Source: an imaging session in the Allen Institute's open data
# One neuron steps up while its neighbours track the water port

A thirsty mouse could draw a water port toward its mouth by raising the activity of one neuron in its motor cortex. For 36 trials that neuron showed no upward trend. Then its activity nearly doubled, and it stayed high for about 40 trials. None of the 142 cells recorded with it gained as much.

This looks like learning, although the mouse had not yet missed a reward and the change saved it less than a second per trial. Meanwhile a fifth of the cells switched on as the port came within 2 mm of its stop, however long the journey had taken. Another group surged during seven brief episodes in which something, apparently not an ordinary lick, touched the port. The conditioned neuron belonged to that group, and its step coincided with one of those episodes.

## The circuit and the task

The upper layers of motor cortex combine input from sensory cortex and thalamus and pass the result to the deeper neurons that command movement. A brain–computer interface lets the experimenter choose which of these upper-layer cells matters for reward. Daie and colleagues (2026, bioRxiv preprint) found that mice in this task raise the chosen neuron's activity within tens of trials, that few other cells change as much, and that local connectivity changes too.

Here 143 cells were imaged 122 µm deep in primary motor cortex, near the top of layer 2/3, in a male mouse nearly ten months old. The genetic driver, Camk2a, labels mainly excitatory neurons. Their calcium indicator, GCaMP8s, was tethered to ribosomes, a design that concentrates it in cell bodies (Grødem and colleagues, 2023, Nature Communications). Activity is given as ΔF/F, the percentage rise in fluorescence above a cell's baseline.

Each trial began with the port withdrawing 7 mm, followed by a tone. Fluorescence above a threshold, in a small patch containing the conditioned neuron, then set the port's forward speed. If the port reached its stop within 10 s, a lick released water. The session held 87 trials in 16 minutes. The gain, meaning port speed per unit of fluorescence, was cut four times and ended at 24% of its starting value.

The mouse's training history is unknown, although it licked the arriving port from the first trial. It sat head-fixed in a tube, so there was no running to measure, and no video was available. All measurements below come from this one session.

## The conditioned neuron

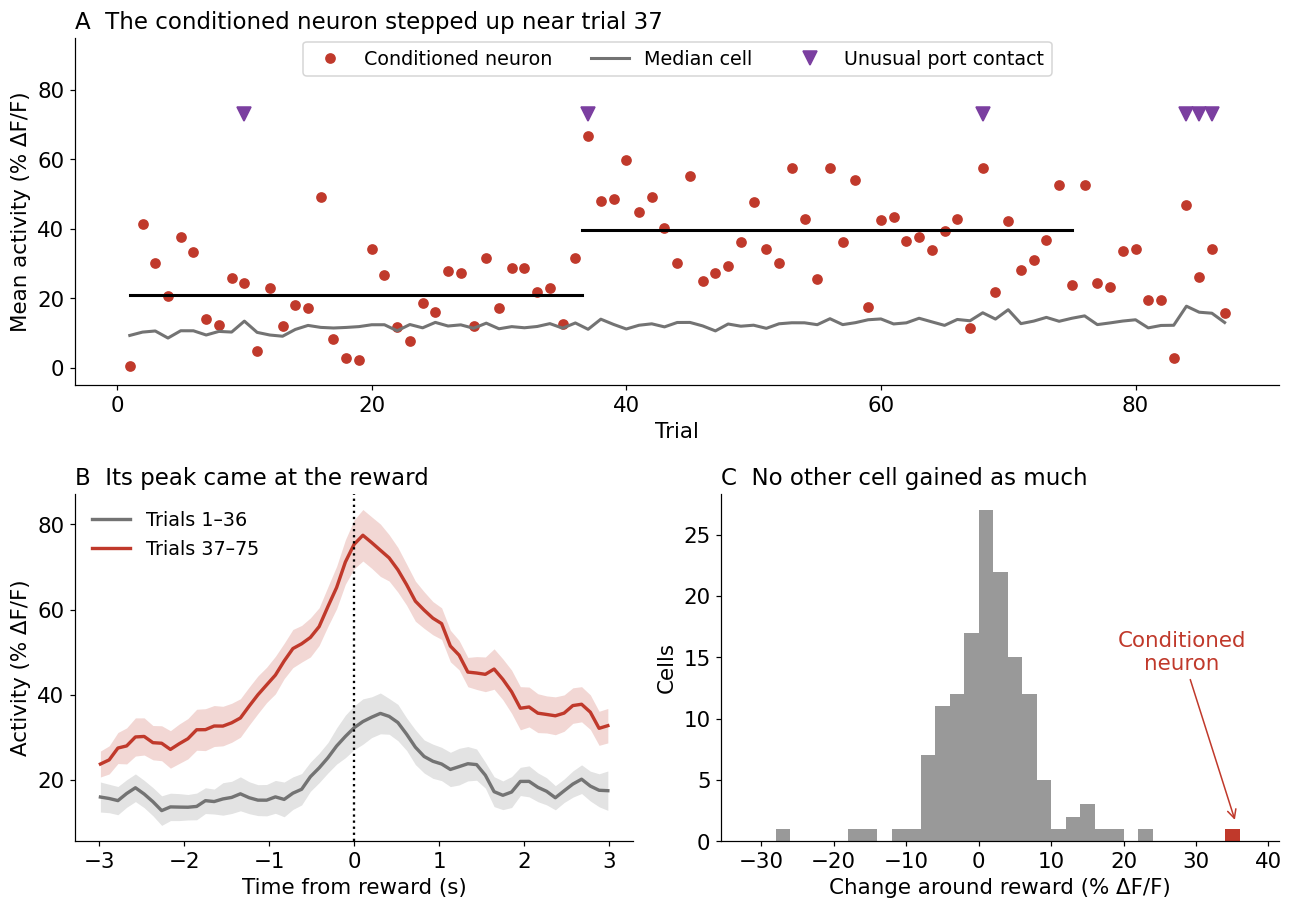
**Its activity rose in a step.** The neuron averaged 21% ΔF/F over trials 1–36 and 40% over trials 37–75. A single step explained 38% of the trial-to-trial variance and a steady ramp 21%, an advantage that noisy ramps rarely produced (p = 0.002). The best estimate of the step is trial 37, with a plausible range of 32 to 43. Activity sagged slowly afterward and averaged 28% in the last twelve trials.

The change was largest in the two seconds around reward, where activity went from 26% to 61%. That gain of 35 points was the greatest in the field. The runner-up gained 22 points and the median cell 1.5. Licking in that window barely changed, from about 11 licks to 12, and a general rise in arousal should have lifted many more cells.

A slip in focus can also brighten a cell abruptly. But across the step the neuron's raw brightness rose 17%, against 3% for its surroundings and 4% for an adjacent cell, and the pattern of background light across the field shifted no more than usual. The response also changed shape: the excess of post-reward over early-trial activity grew fourfold, from 9 to 36 points. The neuron's floor did rise as well, so a small optical contribution remains possible.

A selective increase agrees with the published work. The abruptness suggests that smooth learning curves, averaged over sessions, could hide steps that come at different times in different sessions.

**The stronger response peaked as the port arrived and followed the local network.** After the step, the neuron reached half its peak at about the first lick and peaked 0.1 s after reward. Fluorescence lags firing, however, and allowing for the indicator's decay puts the peak just before the water, with about half of the response on either side. The neuron gained about 35 points in the last second before reward and only 10 in the first two seconds of a trial; the published neurons also gained mostly late in the trial. Between trials, when activity could not move the port, it gained 17.

Some peak near reward is guaranteed, because a burst tends to push the port home and end the trial. Imaginary trials started at random times show how much: they gave 47% around arrival, against an overall mean of 40% and a real value of 61%. This selection therefore explains about a third of the peak.

The neuron did not break away from its neighbours. A weighted sum of the other cells, chosen to predict it before the step, correlated with it at 0.48 on held-out early trials and at 0.71 after the step. The same network fluctuation now went with a response 1.6 times as large. The simplest mechanism is that the neuron became more responsive to input it already shared with nearby cells, through stronger synapses, greater excitability or less inhibition. Calcium imaging cannot distinguish these.

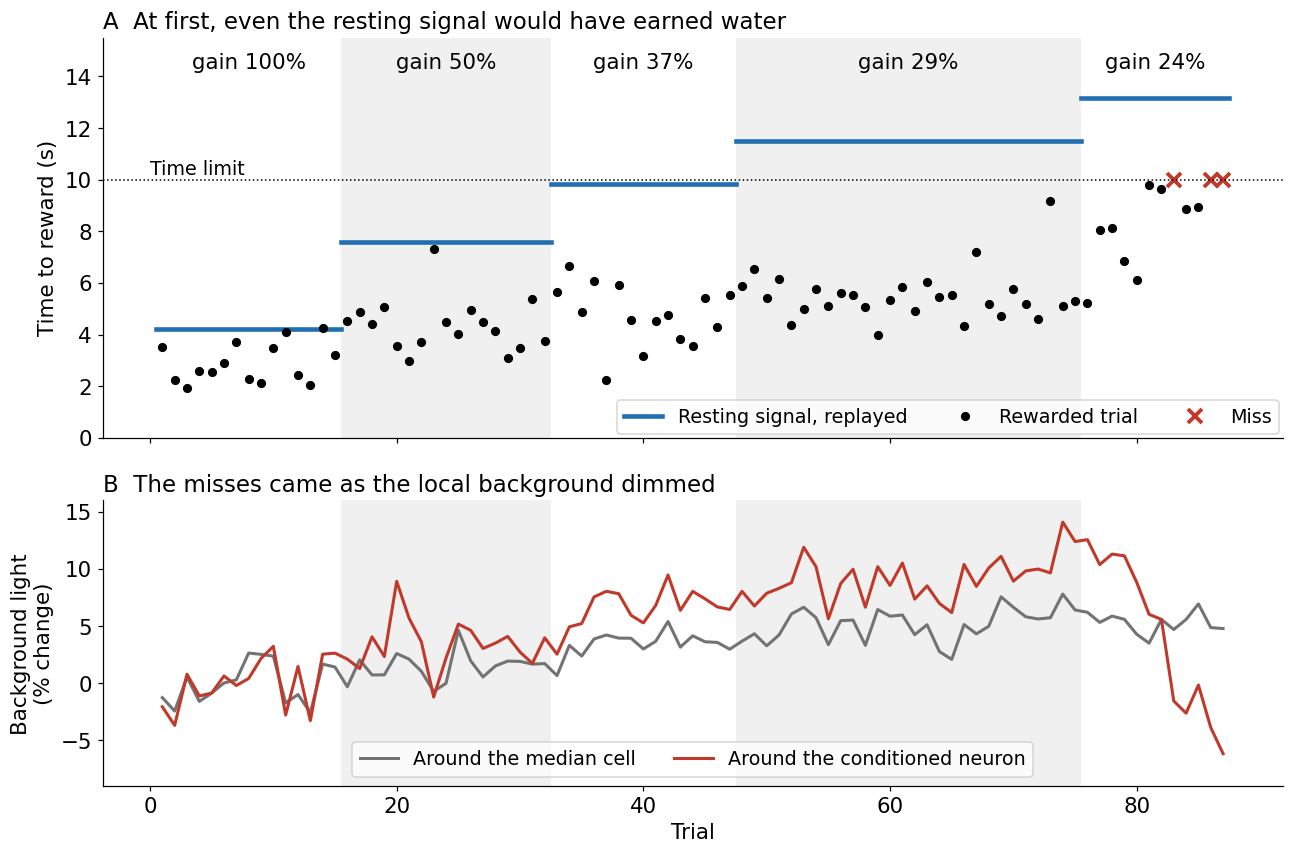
**The neuron was under little pressure, and it had only partial control.** The mouse won the first 82 trials and 84 of 87 overall. Median time to reward lengthened from 2.6 s at the first gain to 5.4 s at the fourth, about twofold for a 3.4-fold cut in gain, and reached 8.1 s at the last.

Much of the early success came free. The threshold sat near the patch's resting brightness, so upward flickers of noise advanced the port, and downward flickers never pulled it back. A recording made at rest, replayed through the same rule at the starting gain, always delivered the port in time, typically in 4.2 s. Pure noise of the same size did equally well. At the final gain the resting signal succeeded less than a fifth of the time, but the signal from before the step would still have won about three-quarters of trials. At the fourth gain, that earlier signal would have needed about 2 s longer per trial than the mouse took. The step in the cell body saved about 0.8 s of this; the rest came from a slow brightening of the surrounding tissue, possibly optical drift.

The cell body filled only about a quarter of the controlling patch, and the adjacent, mostly quiet cell about an eighth. Holding the conditioned neuron at its resting brightness would have left roughly 60% of the port's speed. The port accordingly crept forward, covering 23% of its path in the final second, little more than the 19% expected at constant speed. In the published sessions, bursts produced most of the movement in that last second.

The three misses are poor evidence that the mouse had reached its limit. They came in the final six trials, when the background around the conditioned neuron had dimmed by 10% and the background around the typical cell had not. About three-quarters of the lost control signal came from outside the cell body, which points to local optical drift on top of the low gain. If reward drove the neuron's earlier change, it did so through shorter waits or through pairing with water, because no trial had yet failed.

## The neighbours

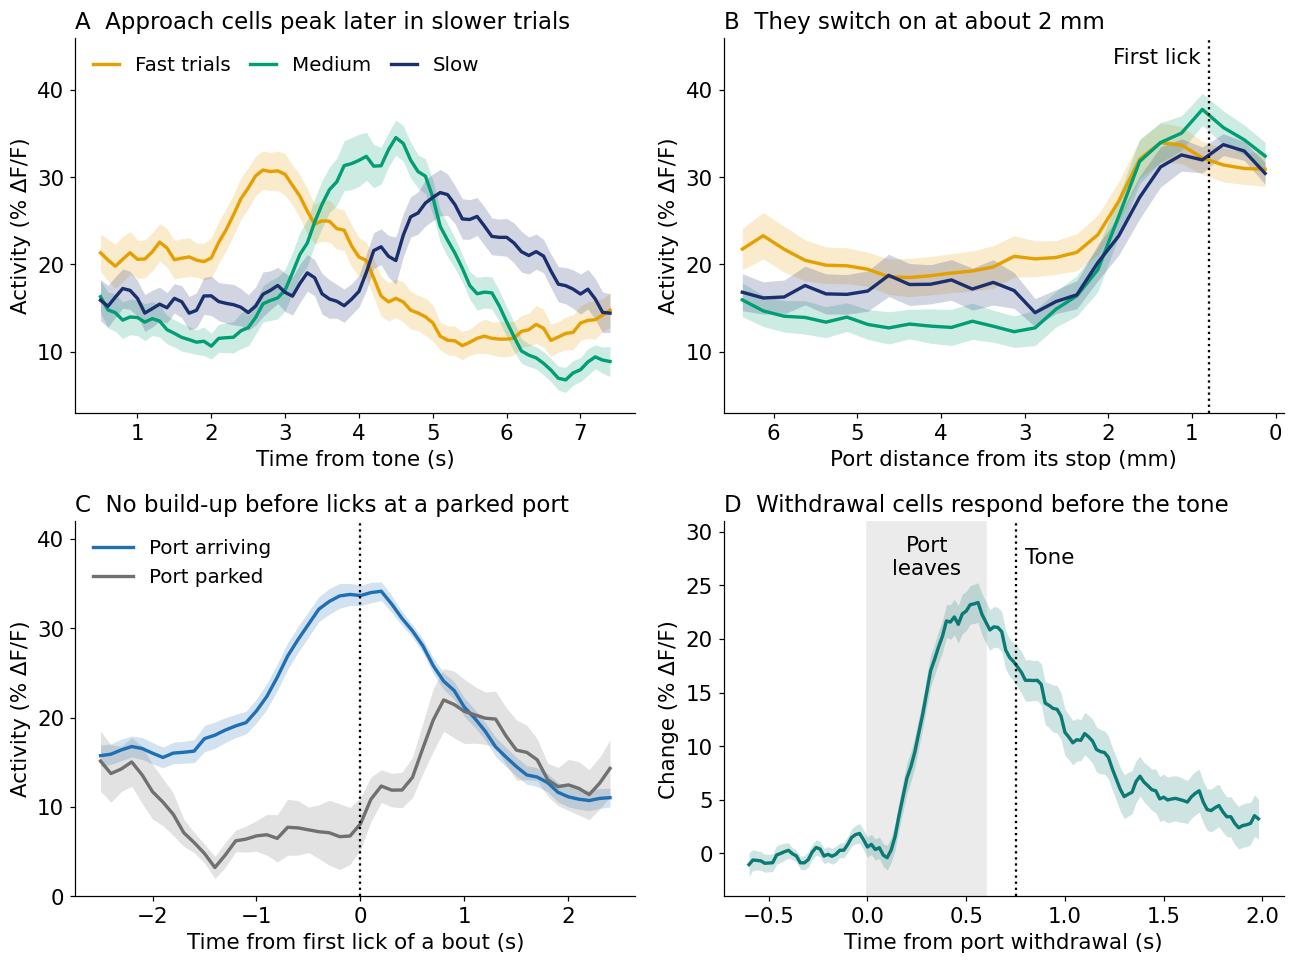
**A fifth of the cells signalled that the port was nearly within reach.** In the second before the first lick, 29 of 143 cells were reliably more active than their average, and 17 were less active. The cuts in gain make it possible to ask what these 29 approach cells follow, because the same journey took very different times.

In the fast, medium and slow thirds of trials, the port came within 2 mm of its stop at 2.3, 3.6 and 4.6 s after the tone. In all three, the approach cells reached half their rise at the same place, about 1.9 mm from the stop. They had not ramped up on the way there. Port position predicted 34% of the variance in their combined activity on held-out trials, whereas elapsed time predicted 8%. Position was the better predictor for 27 of the 29 cells.

The tongue followed 0.6 to 0.7 s later, and it too obeyed distance. The first lick came anywhere from 1.5 to 9.5 s after the tone, but typically with the port 0.8 mm from its stop, and half of all first licks fell between 0.6 and 1.0 mm.

Time remaining until the first lick predicted the group almost as well as position did, so these cells could be preparing to lick. Twelve licking bouts that began between trials, with the port parked, argue against a simple version of that idea. Before those bouts the cells averaged 7% ΔF/F, against about 30% before licks at an arriving port. They did rise to 18% once licking was under way, but in half of these few bouts the port withdrew at about that time.

The likeliest trigger is the port entering the reach of the whiskers or snout. In the published apparatus, a pole on the port gives the whiskers exactly this information. The cells might report the touch itself or the orienting movement it provokes. They were also weakly coupled at rest before the task, with a mean pairwise correlation of 0.09 against 0.03 among other cells, which suggests a standing group with shared input. Their activity around reward did not change when the conditioned neuron stepped up. They led its rise by about 0.8 s, so they are candidates for part of its input.

**The circuit marked a new trial before the tone sounded.** When the port withdrew, 25 cells responded. Together they reached half their peak in 0.3 s and peaked at 24 points above their prior level before 0.6 s. The tone came at 0.75 s, when they were already declining. Only one cell in the field rose significantly further after the tone, although eight cells outside the withdrawal group were above their earlier level by then. A weak tone response could be hidden in the decay.

The port withdrew only after a brief lull in the control signal, so a rebound from quiet could have imitated a response. It did not: 49 similar lulls without withdrawal were followed by a mean change of 0.3 points, against 14 points for real withdrawals. Background light rose only 1%, which argues against an artefact of the moving port.

Fourteen of the 25 withdrawal cells were also approach cells, where chance predicts five. Many of the same neurons thus answered the port both coming and going, and fell quiet while it stood still at the mouth. Movement of a nearby object, or the mouse's reaction to it, describes them better than expectation of water. Activity that appears to anticipate the cue in this task can be a response to the apparatus resetting.

**Activity peaked as drinking began and subsided while it continued.** Forty cells were elevated in the first second after reward, 29 of them from outside the approach group. Water was not what started these 29: together they reached half their peak 0.5 s before it came, at about the first lick. They could follow the port's arrival or the onset of licking.

The recruitment was brief. From 1 to 2.5 s after reward, with the mouse still licking nearly six times a second, only 14 cells were above their average and 32 were below it. The latter included 18 of the 29 approach cells. Drinking did little to suppress them, for they were nearly as quiet when the port was parked and the tongue still. Compared with those pauses, only five cells were lower during drinking and about ten were higher. This patch of cortex was engaged by the transition into drinking more than by drinking itself, as expected if circuits elsewhere sustain the licking rhythm.

In all, 104 cells (73%) clearly rose or fell with some part of the trial. The other 39 followed it only faintly: their time courses in odd and even trials typically correlated at 0.2, against 0.7 for the rest. They were about as bright as the rest, and each produced at least three clear calcium transients, with a median of 10 against 20. Some responded strongly to something the ordinary trial never involved.

## A group for a rare act

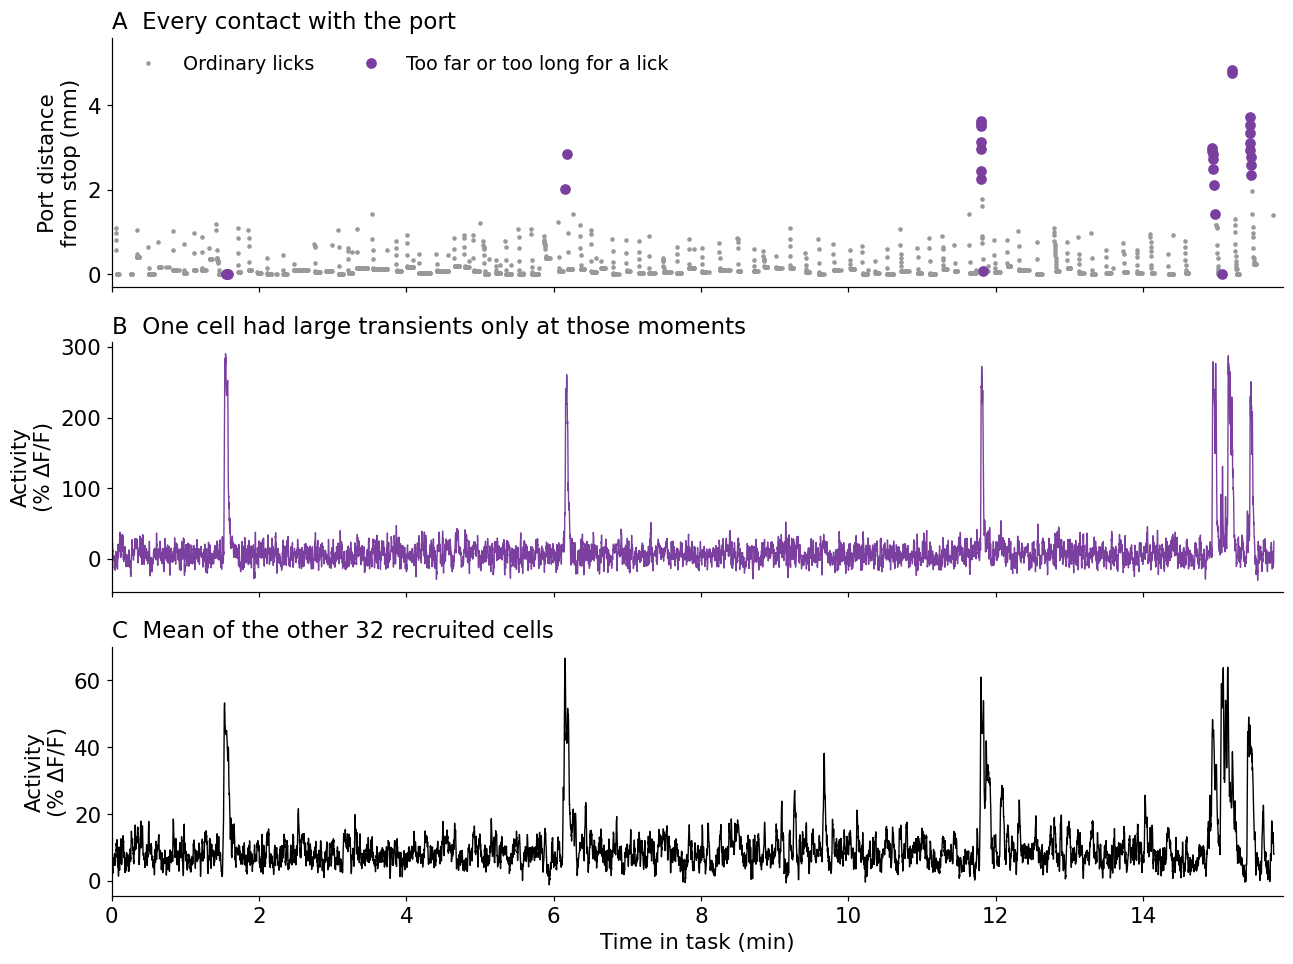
**Seven unusual episodes recruited 33 cells.** An ordinary lick touched the port for about 43 ms, and 99% of such licks came with the port within 1.1 mm of its stop. Of 2,329 contacts, 31 stood apart because the port was more than 2 mm away or the touch lasted over 130 ms. The extremes were 4.8 mm and 430 ms. These contacts clustered into seven episodes. Three were scattered through the session, and four came within 40 s of the first miss.

During the episodes, 33 cells (23%) rose and far fewer fell. The recruited cells averaged 45% ΔF/F, against 10% during ordinary licking at the arriving port, and they began to rise about 1.5 s before the first unusual contact. Cells picked from the first three episodes responded in all of the last four, and the reverse also held. One cell reached 130–290% in every episode and never exceeded 54% at any other time. Few were so exclusive: only eight of the 33 more than doubled their largest peak from other times, and two-thirds also followed the ordinary trial.

The group was nearly separate from the approach cells, sharing one member where chance predicts seven. Movement of the brain is an unlikely explanation, since the changes were large, lasted seconds and were mostly increases, while background light changed by 4% or less.

My guess is that the mouse raised a forepaw, either to reach for the port or to groom. That would explain contact beyond the tongue's usual range, activity that preceded the contact, and the strength of the response in motor cortex. The cluster after the first miss would fit an animal trying something else when waiting failed. Without video the act remains unidentified. What the recording does show is that a cell can be nearly silent through dozens of rewarded trials and still respond in every one of a few rare episodes.

**The conditioned neuron's step coincided with one of these episodes.** The conditioned neuron was one of the 33. The second episode began just before trial 37 and ran through it. The neuron climbed to 150% ΔF/F, the port arrived in about 2.2 s instead of the 4.9 to 6.7 s of the preceding four trials, and water came at the peak of the transient. Transients above 120% had occurred once in the first 36 trials. They occurred 14 times in the next 39, only about a third of them within a second of reward.

For the next 30 trials there were no unusual contacts, and the most selective cell stayed quiet. But the rest of the group flared weakly at least six times, beyond anything in ordinary trials before the step, and five of those flares came with a large transient in the conditioned neuron. The mouse may have kept a smaller version of the movement, although these moments account for little of the step.

Another possibility is that a strong burst, paired with an unexpectedly early reward, strengthened the inputs active at that moment. Hippocampal neurons can acquire a new response in one trial when a dendritic calcium spike modifies the inputs active within seconds of it (Milstein and colleagues, 2021, eLife). A similar rule here would produce both an abrupt change and a stronger peak centred on reward. An equally large transient in trial 16, which came four seconds after the water, left no lasting increase.

This is a guess built on one coincidence. The episodes at trials 10 and 68 produced no step, and the gain had been cut at trial 33, which also lies within the plausible range for the step. The idea does make a testable prediction: in other sessions, abrupt increases should follow large bursts that coincide with reward more often than equally large bursts that do not.

